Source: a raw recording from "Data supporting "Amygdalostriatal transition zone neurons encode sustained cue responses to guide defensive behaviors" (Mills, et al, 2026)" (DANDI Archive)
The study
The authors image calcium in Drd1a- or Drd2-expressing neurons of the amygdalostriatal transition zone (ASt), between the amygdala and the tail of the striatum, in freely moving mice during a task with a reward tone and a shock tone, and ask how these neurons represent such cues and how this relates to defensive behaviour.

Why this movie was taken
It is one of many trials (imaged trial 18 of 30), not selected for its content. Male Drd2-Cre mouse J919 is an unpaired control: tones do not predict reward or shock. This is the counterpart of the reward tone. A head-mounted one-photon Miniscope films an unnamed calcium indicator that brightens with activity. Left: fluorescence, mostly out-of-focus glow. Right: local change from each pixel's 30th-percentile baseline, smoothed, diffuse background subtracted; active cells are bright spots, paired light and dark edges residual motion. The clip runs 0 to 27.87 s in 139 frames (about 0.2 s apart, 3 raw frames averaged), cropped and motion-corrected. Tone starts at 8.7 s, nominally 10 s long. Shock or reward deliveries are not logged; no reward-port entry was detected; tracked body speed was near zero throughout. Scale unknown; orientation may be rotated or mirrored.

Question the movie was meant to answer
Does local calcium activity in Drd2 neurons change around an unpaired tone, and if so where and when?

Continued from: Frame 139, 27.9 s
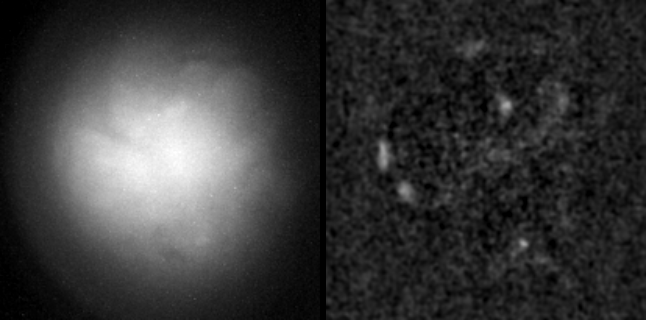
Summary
Drd2 neurons of the amygdalostriatal transition zone, probably mostly spiny projection neurons, generally fire sparsely when excitatory inputs converge. Spikes admit calcium, which pumps and exchangers then clear, so most compact sources here probably report brief firing followed by slower recovery.

At 0 s one source was already bright and then decayed. Others rose at about 2.0–2.4 and 3.6–3.8 s before the population quietened. Between 7.1 and 8.1 s the tissue moved slightly. Two sources rose at 8.1–8.3 s, just before the tone (8.7 s), and the peripheral one peaked across onset. A compact source appeared at 9.1–9.3 s and recovered by 10.5 s. Later in the tone, two cells probably fired near 12 s, a staggered cluster at about 12.9–13.9 s, one strong burst peaked near 14.7 s, and another source rose at 16.2–16.4 s. No clear burst marked expected offset (18.7 s). Sparse activity continued from 20.6 s to the end. Several sites lit up more than once, so some of these events are probably the same cells firing again.

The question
The movie answers this partly. Compact-source activity changes before, during and after the tone, but no group of sources is clearly locked to onset or expected offset. The bright peripheral source began at 8.1–8.3 s and its rise was already slowing after 8.7 s, so the tone neither started nor visibly boosted it. The only candidate onset response is one compact source across the field, starting roughly 0.4–0.6 s into the tone, which resembles the pre-tone transient at 3.6–5.5 s. The activity at 13.9 s comes about 5 s after onset, and similar sparse sources appear at 22.2 and 27.9 s.

One widespread change does follow the tone. The raw diffuse glow starts to fall within about 0.2 s of onset, is about 2.5% down by 10.7 s and recovers by about 13 s. A smaller dip of about 1.5% follows expected offset. The background-subtracted view removes both. They could mean quieter neuropil and out-of-focus Drd2 cells, but illumination, blood or focus could also cause them. In four clips from other mice, the glow change at tone onset stayed within ordinary fluctuation. One unpaired trial cannot settle this, or exclude a weak single-cell effect.

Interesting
1. The glow dips at both tone edges, while compact cells show no matching population change. In striatal cholinergic interneurons, diffuse neuropil signal follows the collective firing of the network (PMC6338468), so a brief population pause is possible here. Confidence is low to moderate that the timing is more than chance, and low for the cause. Average the raw glow over all 30 trials, with a calcium-independent reference channel.

2. The same sites reactivate. The bright source at 0 s, its small elongated neighbour and the narrow outer source of 2.4 s each return, at 25.6, 16.4 and 26.3 s. Repeated firing is more likely than displacement, because the larger tissue shift at 7.5 s did not light them up. Extract cells across trials and compare reactivation and coincident onsets with time-shuffled data.

3. Recovery differs between cells. The peripheral neuron takes about 2.4 s to lose half its signal, whereas the 9.3 s candidate takes about 0.6 s. I am fairly sure of the difference but not its cause: longer firing, larger calcium load, indicator expression or cell type, including cholinergic interneurons. Deconvolve repeated events, label ChAT, and record spikes with calcium in slices.

